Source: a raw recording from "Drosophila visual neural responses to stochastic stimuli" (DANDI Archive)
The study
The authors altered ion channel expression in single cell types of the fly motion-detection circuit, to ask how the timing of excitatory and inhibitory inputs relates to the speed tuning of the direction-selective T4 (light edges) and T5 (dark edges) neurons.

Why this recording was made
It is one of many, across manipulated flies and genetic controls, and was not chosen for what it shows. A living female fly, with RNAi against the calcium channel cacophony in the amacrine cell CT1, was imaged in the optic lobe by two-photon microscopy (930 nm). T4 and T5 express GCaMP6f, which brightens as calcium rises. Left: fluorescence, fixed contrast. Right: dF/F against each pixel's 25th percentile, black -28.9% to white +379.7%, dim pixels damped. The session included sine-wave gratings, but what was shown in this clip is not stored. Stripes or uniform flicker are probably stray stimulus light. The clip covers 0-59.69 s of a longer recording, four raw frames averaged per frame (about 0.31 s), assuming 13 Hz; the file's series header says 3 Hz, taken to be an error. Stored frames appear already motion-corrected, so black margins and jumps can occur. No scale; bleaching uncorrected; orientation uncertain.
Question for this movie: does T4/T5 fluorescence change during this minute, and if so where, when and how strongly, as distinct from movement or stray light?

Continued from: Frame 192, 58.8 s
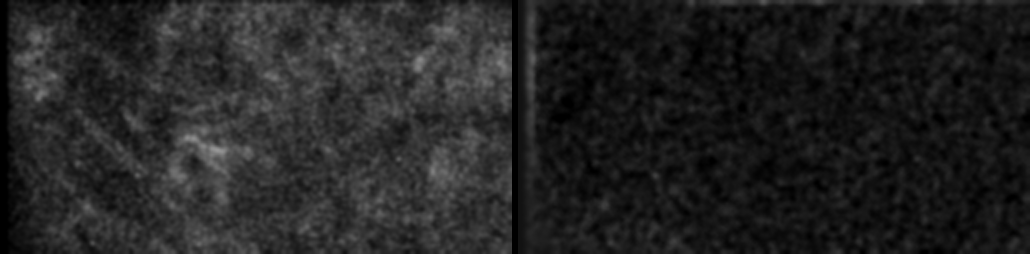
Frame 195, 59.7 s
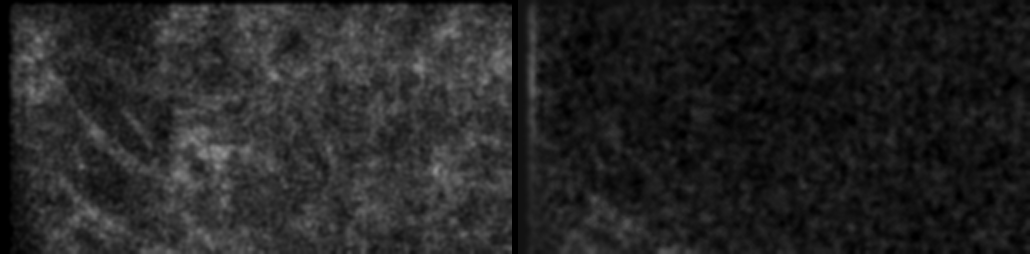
T4/T5 processes on the clump's outer side begin to brighten again as the clip ends, probably the start of another weak response. Diffuse dF/F in the lower outer neuropil rises from about 58.5 s and becomes a patchy band by 59.7 s, about 30% above baseline on average and less than double anywhere. This is the region that also rose weakly from about 9.8 s, before the strong wave at 12 s, and it was active at 34.5 s.

Meanwhile the long neurite can be followed farther toward the clump, a thin third process appears near the lower edge, and the clump's upper branch broadens into a diffuse patch. Calcium in fixed, normally dim processes could reveal them, and so could a slight change of focus; the tissue stays in register to within a very small shift. Several other flies of the dataset also brighten in these last seconds, which favours a shared stimulus, though so weak a rise stays uncertain.

The opposite side stays near baseline, against uniform stray light. Whether this rise would grow into another wave is cut off.

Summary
T4 and T5 compute the direction of light and dark edges by comparing excitation and inhibition that arrive with different delays. CT1 supplies part of that inhibition to each column, and losing cacophony should change its calcium signals and GABA release. In this fly the labelled processes mostly rest near baseline, broken by brief calcium responses that travel across the retinotopic map. After early settling of the tissue (by 2.5 s), a strong wave ran from 12.0 to about 15 s: the outer neuropil lit from its upper part downward, and a narrow strip along the neuropil boundary lit in order from near the clump to the far edge. A weak patch repeated that course at 24.3-25.8 s. At 32.9-35.7 s a second strong wave ran the opposite way in both neuropils, along a parallel strip nearer the quiet neuropil. A small response at 45.2-46.5 s followed that second direction. Real movement came at about 43-45 s and brought no bright zone. A weak rise at 58.5-59.7 s was cut off by the clip's end.

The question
Yes. T4/T5 fluorescence changes strongly, locally and briefly, and the main changes are best read as calcium responses. Local regions exceed the dF/F ceiling (about fivefold) at 12.3-14.5 s and in small parts at 33.2 and 34.5 s; the 45 s response is nearly fourfold in one spot, and the 25 s sweep adds only about half of baseline. Each site in the strong waves stays above half its peak for about 0.6-0.9 s, and sites light in order, crossing the strip in about 1.4 s each way. During both waves the quiet neuropil and resting neurites hold their places, while the clear displacement at 43-45 s raised almost nothing, so movement is not the main cause. Most of the neuropil is spared, against uniform stray light. Five other flies of the dataset, three of them controls, respond at about the same four times, and in most the strongest zone travels in the same directions, which points to a shared visual stimulus. Small depth changes remain possible, above all in the slow rise of the clump and edge at 25-30 s. The stimulus is not stored and controls respond too, so nothing here measures CT1's effect.

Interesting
1. The two strong waves run in opposite directions along parallel, slightly offset strips. They may be adjacent lobula plate layers, which carry opposite preferred directions [PMC7069908]. High confidence in opposite travel, moderate in the layer identity. Present single edges in known opposite directions and map each site's preferred direction.

2. Each direction has a strong response and a weaker one about 11-13 s apart (12 and 25 s, 33 and 46 s). The weaker one could reflect edges of opposite contrast, so that T4 and T5 contribute unequally, or a different speed or position. Low confidence. Repeat light and dark edges at several speeds, with the stimulus times recorded, in knockdown and control flies.

3. Thin neurites beside the clump light up on their resting courses when particular parts of the outer neuropil are active, the short one at both 12.0 and 35.1 s. They could be T4/T5 axons or branches linking two maps of the same visual space. Moderate confidence that the signal is calcium, low in the wiring. Label single cells, add a calcium-insensitive red marker and image faster to see which end lights first.

